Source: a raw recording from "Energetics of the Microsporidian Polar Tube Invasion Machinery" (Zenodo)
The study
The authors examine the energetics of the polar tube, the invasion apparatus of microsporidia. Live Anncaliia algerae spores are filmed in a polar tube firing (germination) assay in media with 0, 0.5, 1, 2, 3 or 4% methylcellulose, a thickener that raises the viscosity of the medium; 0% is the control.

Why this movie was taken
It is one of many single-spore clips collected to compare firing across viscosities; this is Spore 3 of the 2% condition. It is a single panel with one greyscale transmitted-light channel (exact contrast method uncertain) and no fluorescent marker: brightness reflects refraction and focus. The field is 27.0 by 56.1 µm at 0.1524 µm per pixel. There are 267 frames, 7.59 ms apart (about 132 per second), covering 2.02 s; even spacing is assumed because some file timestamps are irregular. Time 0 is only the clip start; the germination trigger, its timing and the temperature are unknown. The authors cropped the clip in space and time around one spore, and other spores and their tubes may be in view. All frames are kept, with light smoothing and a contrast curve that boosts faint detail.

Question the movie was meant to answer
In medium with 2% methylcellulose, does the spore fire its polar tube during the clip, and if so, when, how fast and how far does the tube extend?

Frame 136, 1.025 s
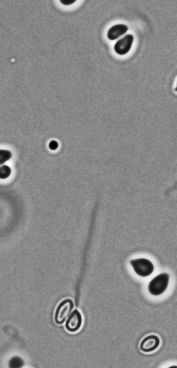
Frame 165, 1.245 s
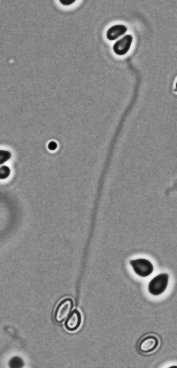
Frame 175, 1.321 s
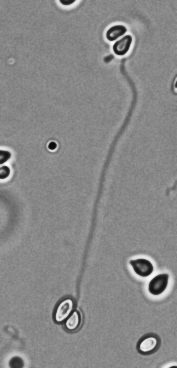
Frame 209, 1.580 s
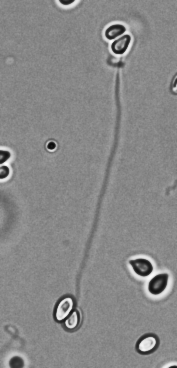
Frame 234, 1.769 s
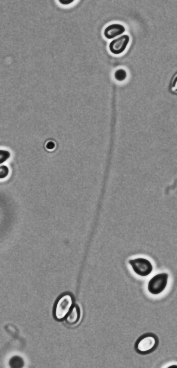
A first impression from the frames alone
Long pause with a full tube, then a roughly 20 ms emptying wave from the spore end outward. Seen: fast extension ends at about 1.10-1.14 s. The tube stays dark along its length until about 1.72 s. It then loses contrast first at the spore end (about 1.747 s) and 15-20 ms later at the far end, just as the droplet grows fastest. Unfired spores and the small round body do not fade with it. Inference: dense cargo already filled much of the tube during the pause, and its rear then swept out at about 1 mm/s, faster than the tube's own peak of about 370 µm/s. A delayed opening of the far end, late release of pressure or a plug giving way could set the pause. Established knowledge: sporoplasm leaves after extension, and cargo pausing within tubes has been discussed elsewhere, so the new part is the ordered, very fast terminal sweep with a clear delay. Only two or three frames resolve the sweep.

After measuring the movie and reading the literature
Injection tube pales as its cargo bursts out
After a microsporidian spore fires its injection tube, the tube looks full for a while and then pales within a few hundredths of a second as a droplet grows near its far end; in this one movie the paling begins near the spore but ends everywhere at nearly the same time, so it is not a simple emptying wave.

A microsporidian spore infects by firing a hollow tube and passing its cell contents through it. The first reader saw a long pause and then an emptying wave from the spore outward. The fade is real, but the simple wave is not supported.

Evidence against comes first. A travelling front should show the same delay at every depth of fading. In the main movie the early fade is ordered from the spore (1.1-1.25 ms/µm at 75% of contrast left), the midpoint less so (about 0.8), and the late fade not at all (about 0 at 25%). With a fixed path, two of four metrics lose even the early order. The midpoint fit of 1.2-1.9 mm/s is therefore not one front speed. The full order appears in 0 of 5 other movies: one 2% tube starts early at both ends, two tubes show no significant trend, and a 0% tube runs tip-first with a focus confound. The pause was overstated: the tip moved strongly until about 1.43 s, leaving at most about 0.28 s. The droplet appears at or before the first fade, and over half its apparent volume comes after the midpoint has passed the far end. A 100-nm tube would hold about a tenth of that volume (my arithmetic; droplet size is a threshold estimate).

What holds: tube contrast falls to about 40% within a few frames while unfired spores do not fade, and the cross-section keeps its shape. Counting the main movie, contrast falls in 5 of 5 movies where material emerges, clearly in three and partly in two, and stays steady in the one without a droplet, measured along its trace.

Could processing make it? No frames repeat and the background is constant. Smoothing and the asinh display curve cannot create the fade, but the curve may shift level-by-level timing. The three-frame or five-frame averaging was used only to find the path; intensities came from single frames, and a fixed path keeps the midpoint order. Cropping excludes neither end of the traced tube, though the tip loop is partly hidden. Movement in height overlaps the fade and could distort the order.

The best account is the tube's side of terminal cargo expulsion. Whether dense contents leave, the tube thins, or both, is untested, as is what held the pause. The nearest paper opened, PMC7526891, reports the static phase, pausing nuclei and cargo emergence in this species; the source paper models abrupt expulsion by wall buckling or bubbles. What remains as new is a label-free time course, and a one-clip lead that fading starts near the spore. Figures were unavailable.

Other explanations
1. Rear of a dense cargo column sweeping to the tip (about 25%). For: 75% and 50% levels are ordered from the spore in the main movie. Against: the 25% level is simultaneous; order in 0 of 5 other movies; over half the droplet appears after the midpoint has passed; a 100-nm bore about 35-40 µm long holds about 0.3 fL (my arithmetic) against about 4 fL apparent droplet (threshold-based, may be inflated or swollen). A dispersed or accelerating rear could soften the first objection.
2. Tube thinning or dilution as pressure falls (about 45%). For: simultaneous completion, spore pulled during the fade, thinner emptied tubes in another species. Against: pressure released at the tip should start the fade there, and the main movie starts at the spore.
3. Movement in height or focus (about 10% as main cause, more likely to distort the timing). For: spore shift from frames 230-232 overlaps the fade; slow stage focus drift. Against: unchanged profile shape and stable neighbours.
4. Timing, duplication or display scaling (about 1% for the fade). An asinh curve could alter level-by-level times but not create a fade.
5. Cause of the pause (tip opening, wall buckling, cavitation, plug): cannot be separated here.

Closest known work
Nearest: PMC7526891 (passages opened): A. algerae static phase 790 ± 360 ms, cargo emergence, nuclei pausing in all seven movies, speeds about 270 µm/s, and incomplete firings with no cargo. Same: pause, then expulsion. Differs: nuclei and tube length, not label-free tube contrast.
PMC10942582 (passages opened): source paper; abrupt second-stage expulsion and buckling model. Same stage; no emptying order found.
PMC10931468 (passages opened): Vairimorpha necatrix; stasis, shortening after cargo emergence, cargo-filled (>120 nm) versus thinner empty tubes by cryo-ET. Same full-to-empty change; static snapshots, other species.
PMC10865828 (abstract only, not opened): polaroplast transport through the tube.
Left as new: the time course of the label-free fade, and in one clip its earlier start near the spore.

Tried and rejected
A single front speed of about 1.5 mm/s: dropped, since slope depends on level. Duplicate frames and background jumps. Defocus as main cause of the fade. The first 0.5% trace was misplaced and discarded, redone; its distal bins are unusable near an overlying spore. Speeds printed for other movies are not used: non-significant (p=0.25, 0.73, 0.37) or, in 0% spore 7 (tip-first, p=0.0035), confounded by focus crossing. The first box test for 2% spore 8 followed focus drift and was replaced by a traced measurement. Spore shifts after about frame 242 are unreliable. Not run: labelled cargo, faster filming, other clips in the archive.

